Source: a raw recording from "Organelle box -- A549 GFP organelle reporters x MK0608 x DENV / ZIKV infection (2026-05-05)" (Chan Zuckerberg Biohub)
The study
Live human A549 lung adenocarcinoma cells carrying one GFP organelle marker and one mCherry virus reporter are filmed in 3D by spinning-disk confocal, uninfected or infected with dengue or Zika virus, with the replication inhibitor MK-0608 or DMSO.

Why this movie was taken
It is one of 10 fields of the Zika-infected, DMSO (vehicle) well; uninfected wells with DMSO or MK-0608 are for comparison. Fields of one well may overlap and are not independent replicates. Top left: GFP-G3BP1 (stress granule marker), maximum projection that may miss part of the cell depth. Top right: label-free phase, one plane. Bottom left: mCherry pAL17, a ZIKV translocation sensor; from general knowledge, such sensors are anchored in the endoplasmic reticulum and enter the nucleus once cut by viral protease. Bottom right: merge, GFP green, mCherry magenta. Four frames, at 0, 6, 12 and 18 h after the first; filming began a few hours after virus addition (exact time and dose not given). 0.353 µm per pixel. Gamma 0.7, fixed contrast, bright parts can saturate; no bleaching, drift or focus correction. Cells can move, divide or detach unseen between frames.

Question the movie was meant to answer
Do the distributions of G3BP1 and the virus sensor, and the cells' appearance, change over 18 h in the Zika-infected well, and in which cells?

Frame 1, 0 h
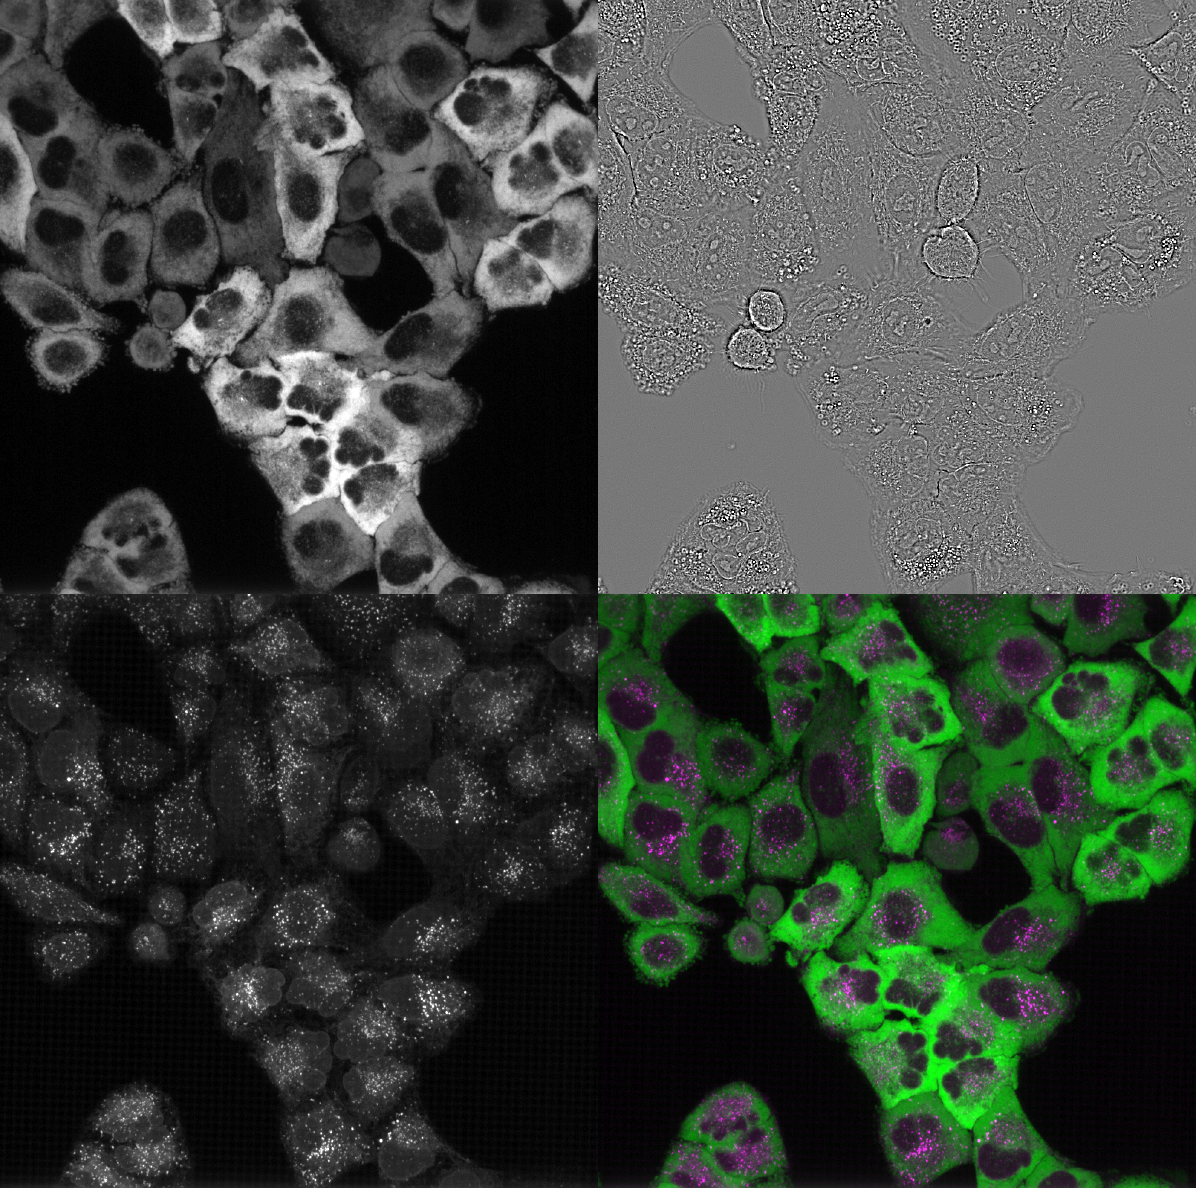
These A549 cells report on two sides of a Zika infection. G3BP1 is an RNA-binding protein that normally stays dispersed in the cytoplasm. When translation initiation stalls, it condenses with untranslated mRNA into stress granules, a response that flaviviruses, in other work, often suppress. Zika makes its polyprotein at the ER and remodels ER membrane into replication sites beside the nucleus. Its NS2B-NS3 protease should cut the ER-anchored sensor, freeing mCherry to enter the nucleus. With only DMSO present, replication is not blocked.

Neither reporter yet shows a clear response. G3BP1 is almost entirely dispersed and excluded from nuclei, without clear stress granules; its level differs widely among neighbours, probably through uneven reporter expression. Many cells, including the central high-G3BP1 cluster, have lobed or crescent-shaped nuclei, seen as G3BP1-poor areas curving around a granular juxtanuclear zone. Cells in the uninfected wells look much the same at this time, so this is probably the cell line's own nuclear irregularity around its perinuclear organelles rather than a sign of viral replication compartments. Other cells keep smooth oval nuclei.

The sensor lies mainly in cytoplasmic puncta, possibly lysosomal or aggregated mCherry, with a faint signal over some nuclei. Uninfected cells show both features, so they are the sensor's baseline and do not show that cleavage has begun. Most cells remain spread; two rounded pairs could be dividing or detaching.

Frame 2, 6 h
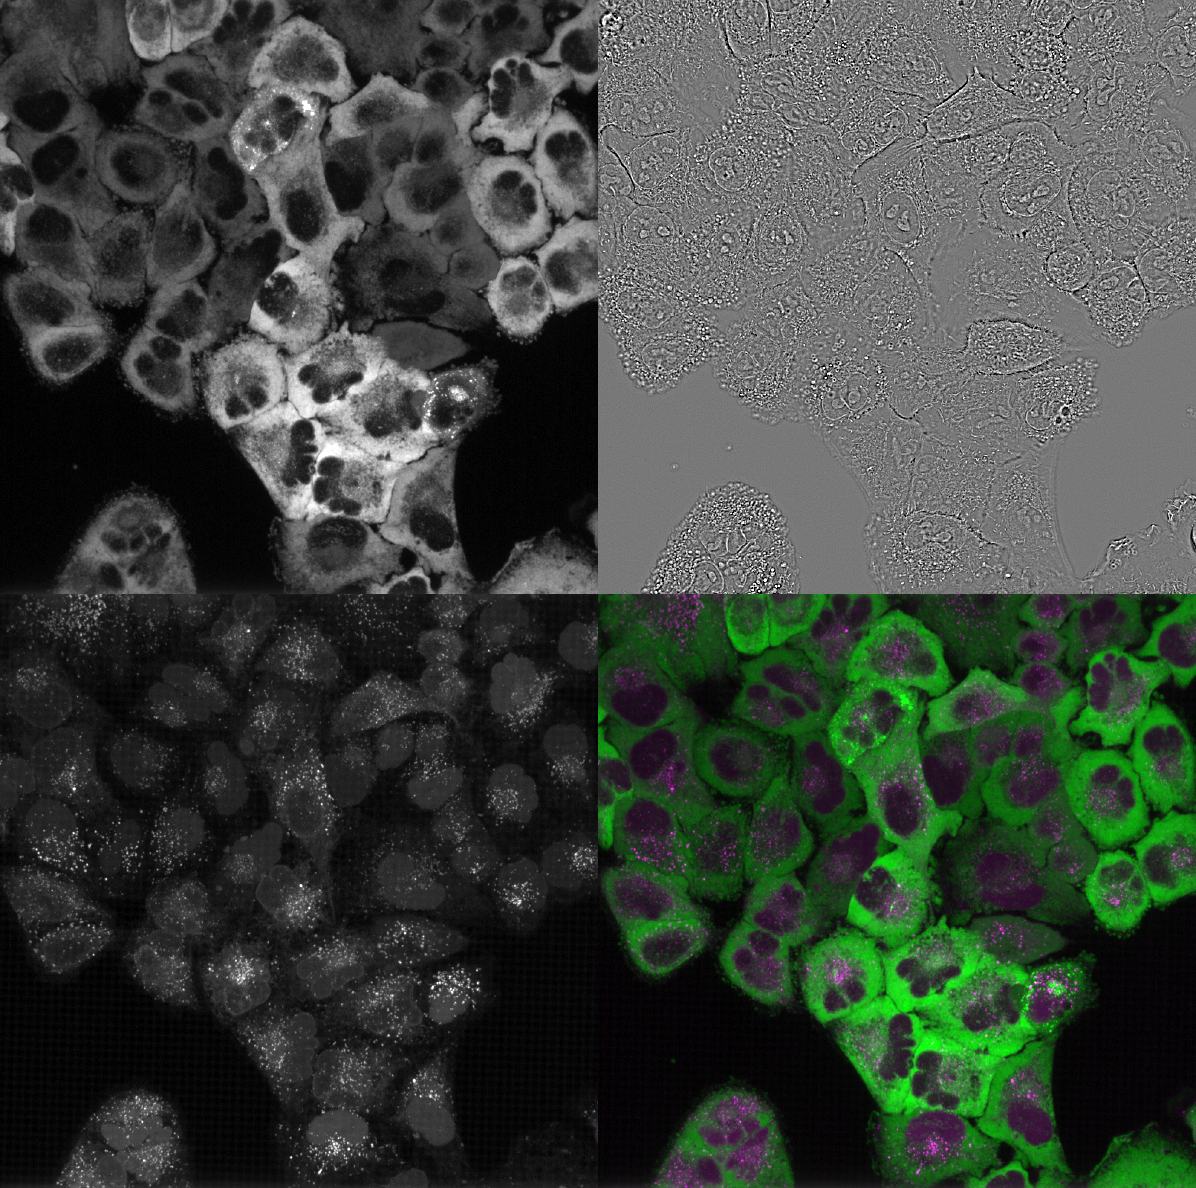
The sensor is responding before G3BP1 in most cells. Its mCherry now fills more nuclei diffusely: about 44% of segmented nuclei are at least 1.3 times brighter than the cytoplasm around them, against about 20% at 0 h, while uninfected fields stay near baseline. Cytoplasmic puncta persist. Viral protease activity has therefore probably spread or strengthened; a similar ER-anchored reporter began entering nuclei about 8 h into dengue infection (PMC9640912). Several G3BP1-poor lobes coincide with the nuclear mCherry, which identifies them as lobes of the nucleus rather than vacuoles.

Two cells have clearly condensed G3BP1, while most neighbours keep it dispersed. The one at the right edge of the high-G3BP1 cluster carries round peripheral foci plus a compact juxtanuclear cluster and has little diffuse G3BP1, as expected if protein moved from cytosol into granules. Its sensor-filled nucleus and dark vesicles suggest an infected, stressed cell. The other, near the top of the central strip, has irregular clumps along its margin and a nucleus no richer in sensor than its neighbours', so its stress may have another cause. The sensor-positive cells without granules would fit viral suppression of the response, with occasional escape; in Zika-infected Huh7 cells only about 10% formed stress granules at 24 h (PMC6613768).

The rounded pairs are gone; whether they respread or detached is unresolved. There is no widespread cell loss.

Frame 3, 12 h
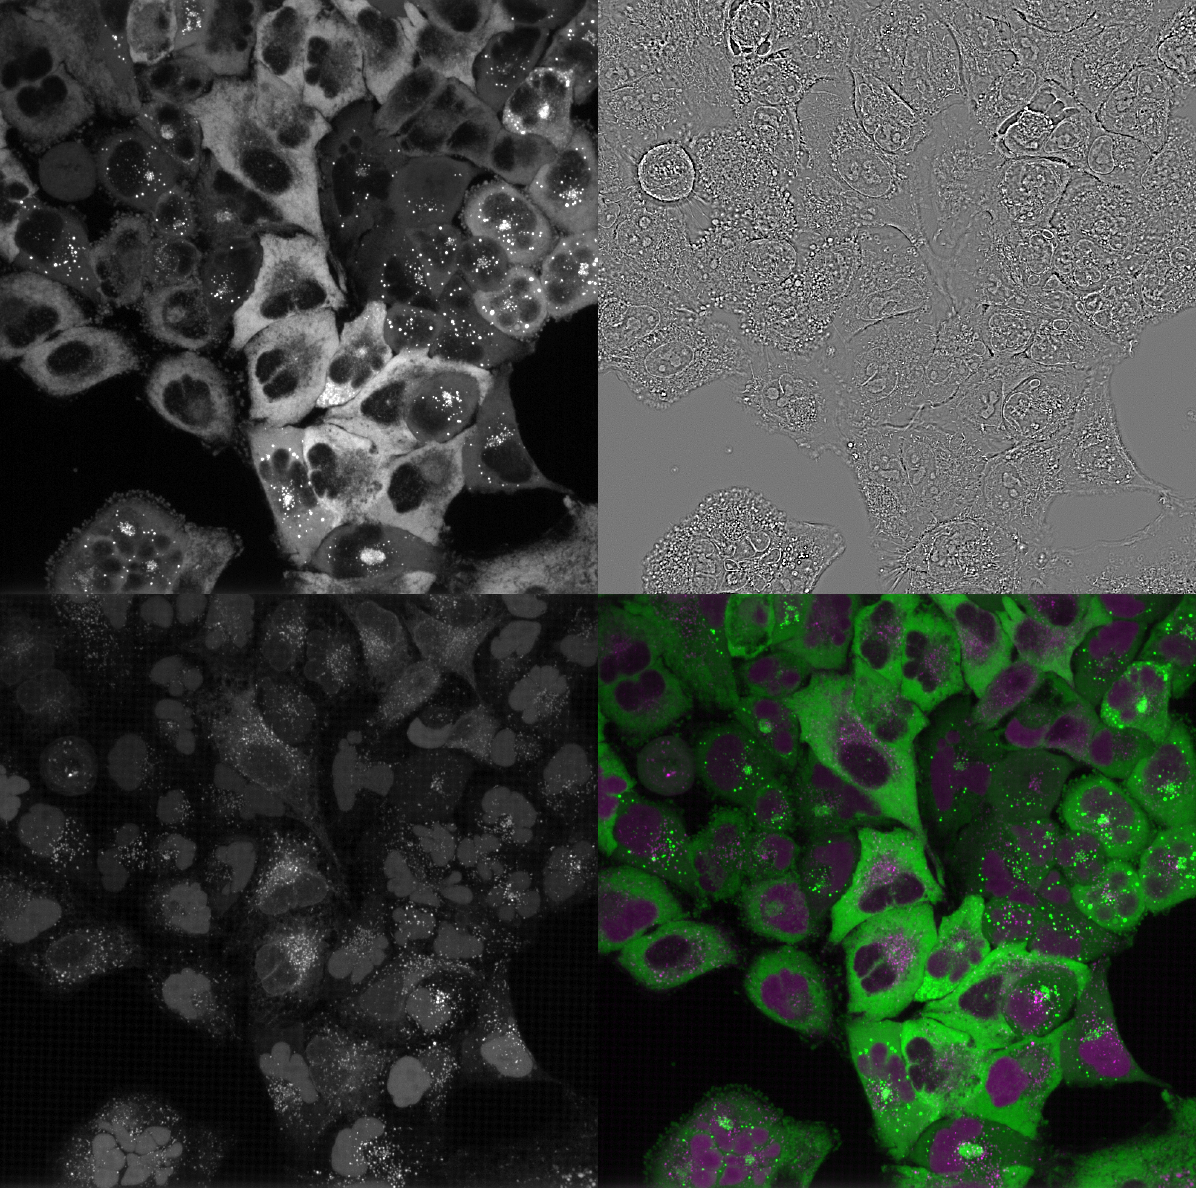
G3BP1 condensation has spread from two cells to many, so translational stress or failing viral suppression is now common; this weakens my earlier reading of rare escape. The density of G3BP1 spots has risen about 2.7-fold since 6 h, with no such rise in uninfected fields. The tight lower-left island, granule-free at 6 h, now carries scattered round foci plus two dense juxtanuclear clusters, probably in at least two cells, and the lowest cell of the central group has one compact cluster cupped by its nucleus. Clusters like these suggest G3BP1 gathering at or beside viral replication compartments, as reported with viral dsRNA in Zika-infected Huh7 cells (PMC6613768), although granules collected near the centrosome or overlapped by projection could look similar. The small round foci need not be classical stress granules: A549 cells answering double-stranded RNA can instead form small, spherical G3BP1 bodies that depend on RNase L, which degrades RNA (PMC7008361). Low-G3BP1 cells form foci too, so high reporter level alone is not the trigger.

Sensor mCherry fills more nuclei more strongly, including most granule-bearing cells, while the surrounding cytoplasm dims, as expected if anchored sensor is being cut and moved. Several sensor-positive cells keep G3BP1 dispersed, so granules probably follow protease activity after a variable delay. A few central cells retain sensor-poor nuclei and dispersed G3BP1, suggesting earlier infection or none. One rounded cell at left has a central plate across it and no nucleus, so it is probably in mitosis; most cells remain attached.

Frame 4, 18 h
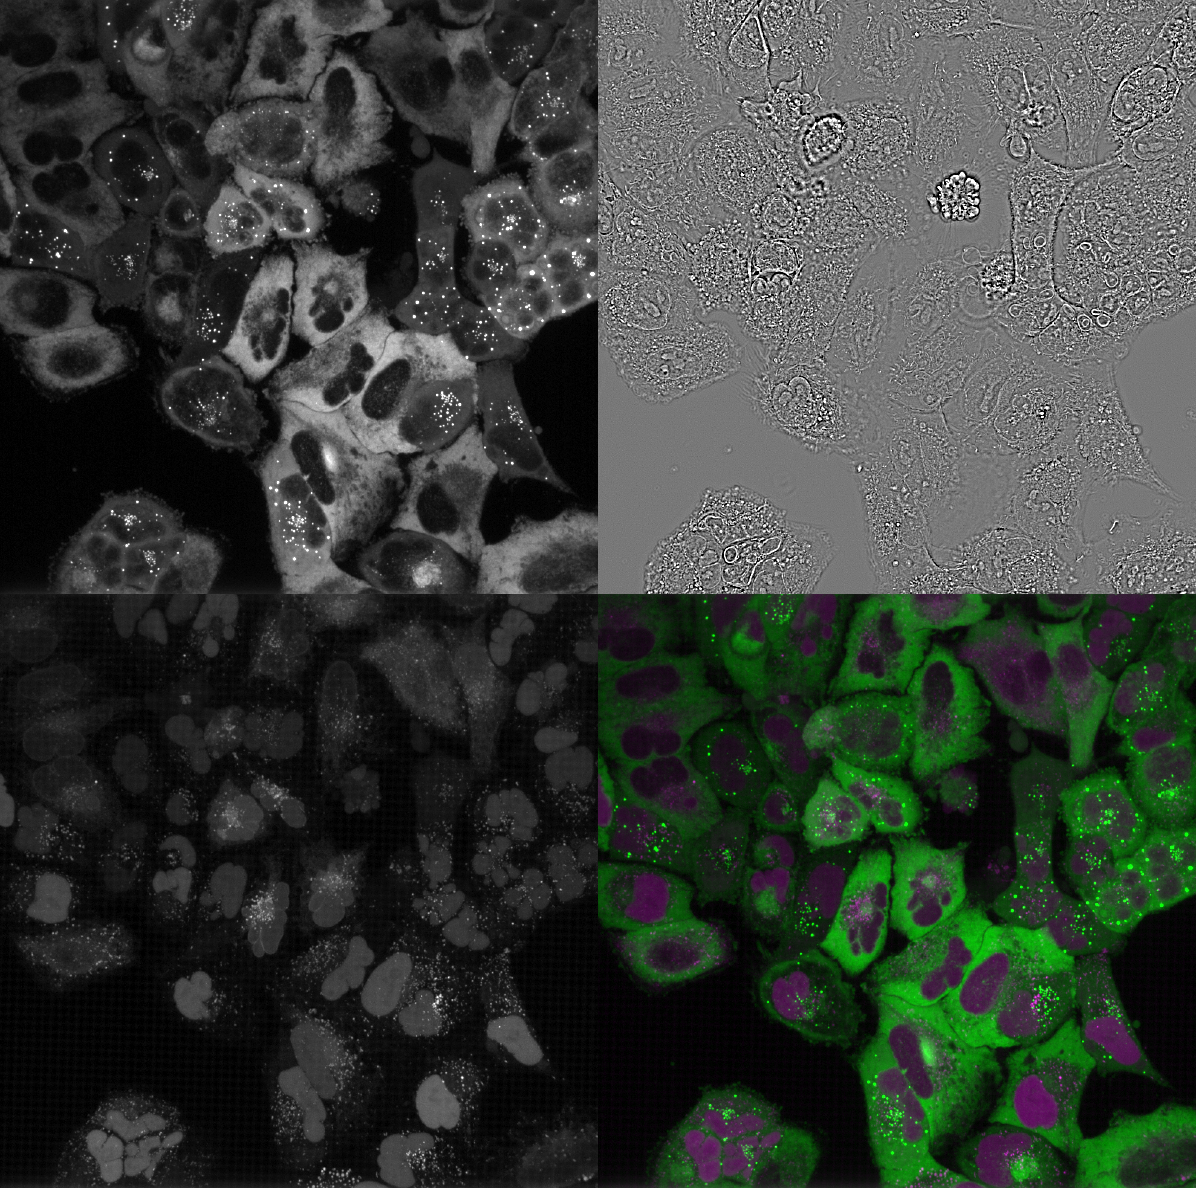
Individual central cells are still converting, although across the field the shares of sensor-positive nuclei and of G3BP1 spots have levelled off since 12 h, and some cells now appear to be dying. Several central cells with sensor-poor nuclei at 12 h, including the neighbour pressed against the round granule-bearing cell, now have sensor-filled nuclei while G3BP1 stays dispersed; that neighbour's nuclear signal has about doubled. They were therefore probably at an earlier stage rather than uninfected, which supports protease activity preceding granules. At the left edge of the central group, a sensor-positive cell has since formed foci and lost much of its diffuse G3BP1.

Most granule-bearing cells keep their foci, suggesting prolonged stress, but the lowest central cell's compact cluster has loosened, so these assemblies can remodel. One central cell has gained a smooth juxtanuclear G3BP1 patch, perhaps at a replication compartment or simply in thicker cytoplasm.

A shrunken, blebbed cell with G3BP1 foci and sensor signal now sits in a newly opened central gap, suggesting apoptosis, and a granular remnant beside the gap and a refractile rounded cell nearby may also be dying. Occasional rounded, vesicle-covered cells occur without virus too, so these deaths cannot be pinned on Zika. Most cells remain attached, and several, at the upper left, in the left-hand pair and along the upper edge, keep sensor-poor nuclei and dispersed G3BP1; they may be uninfected or at an early stage.

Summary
Zika makes its proteins and replicates on ER membrane beside the nucleus. Its protease should release the sensor's mCherry into the nucleus, while stalled translation can drive G3BP1 into stress granules. At 0 h, G3BP1 was almost entirely dispersed and sensor mCherry lay mainly in cytoplasmic puncta, much as in uninfected cells. Many nuclei were already lobed around a juxtanuclear zone, but so were nuclei in the uninfected wells, so this is probably a trait of the cell line. By 6 h, mCherry filled more nuclei, but only two cells had clear G3BP1 condensates. By 12 h, foci had appeared in many cells, scattered or clustered beside the nucleus, and most of these cells had sensor-positive nuclei. By 18 h, several central cells had gained nuclear sensor while G3BP1 stayed dispersed, most granule-bearing cells kept foci, the field-wide totals had levelled off, and a shrunken, blebbed cell suggested apoptosis. The simplest reading is asynchronous infection in which protease activity often precedes G3BP1 condensation by a variable delay. Most cells stayed attached.

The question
Yes for both reporters, though not in every cell. Nuclei at least 1.3 times brighter in sensor than the cytoplasm around them rose from about 20% at 0 h to 44, 64 and 61% at 6, 12 and 18 h; three uninfected fields stayed at 7 to 28%. G3BP1 spot density was flat to 6 h, then rose about 2.7-fold by 12 h and held; the uninfected fields showed no such rise. Foci are most numerous in the right-hand group, but also occur in dim cells at left and in the isolated lower-left island; most of these cells are sensor-positive. Several cells, notably at the upper left and along the upper edge, still had sensor-poor nuclei and dispersed G3BP1 at 18 h. Appearance changed least: nuclear lobing is not specific to infection, and death-like blebbing is clear in one cell at 18 h. The comparison ties both reporter changes to the Zika well, and a second field of that well shows them too, but this is still one infected well. Which cells are infected is inferred from the sensor, and six-hour gaps limit tracking.

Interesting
1. Lobed nuclei are not an infection sign here. At 0 h, irregular outlines were about as common in this field as in uninfected fields (58% of segmented nuclei against 37 to 60%), and they curve around similar granular zones. Confident that lobing exists without virus; a small added effect later is not excluded. Test: nuclear-envelope and ER markers in infected and uninfected wells, with shape scored blind.

2. G3BP1 assemblies differ: from 6 h onward some cells carry round foci, others compact or smooth juxtanuclear patches. They could be canonical granules, RNase L-dependent bodies, which A549 cells form in response to double-stranded RNA (PMC7008361), or G3BP1 near viral RNA. Confident of the shapes, unsure of identity. Test: compare RNase L- and PKR-knockout cells, stain for dsRNA, viral RNA and eIF3, and add cycloheximide, which should dissolve canonical granules; RNase L bodies resisted emetine, a related translation inhibitor, in that study.

3. Many of the brightest central cells stay free of foci even with sensor-filled nuclei, while dimmer cells at right and left carry many. Infection timing, shared lineage, or loss of diffuse G3BP1 into foci could explain this. Low confidence from one field. Test: frequent imaging, lineage tracking and spatial statistics across independent wells.

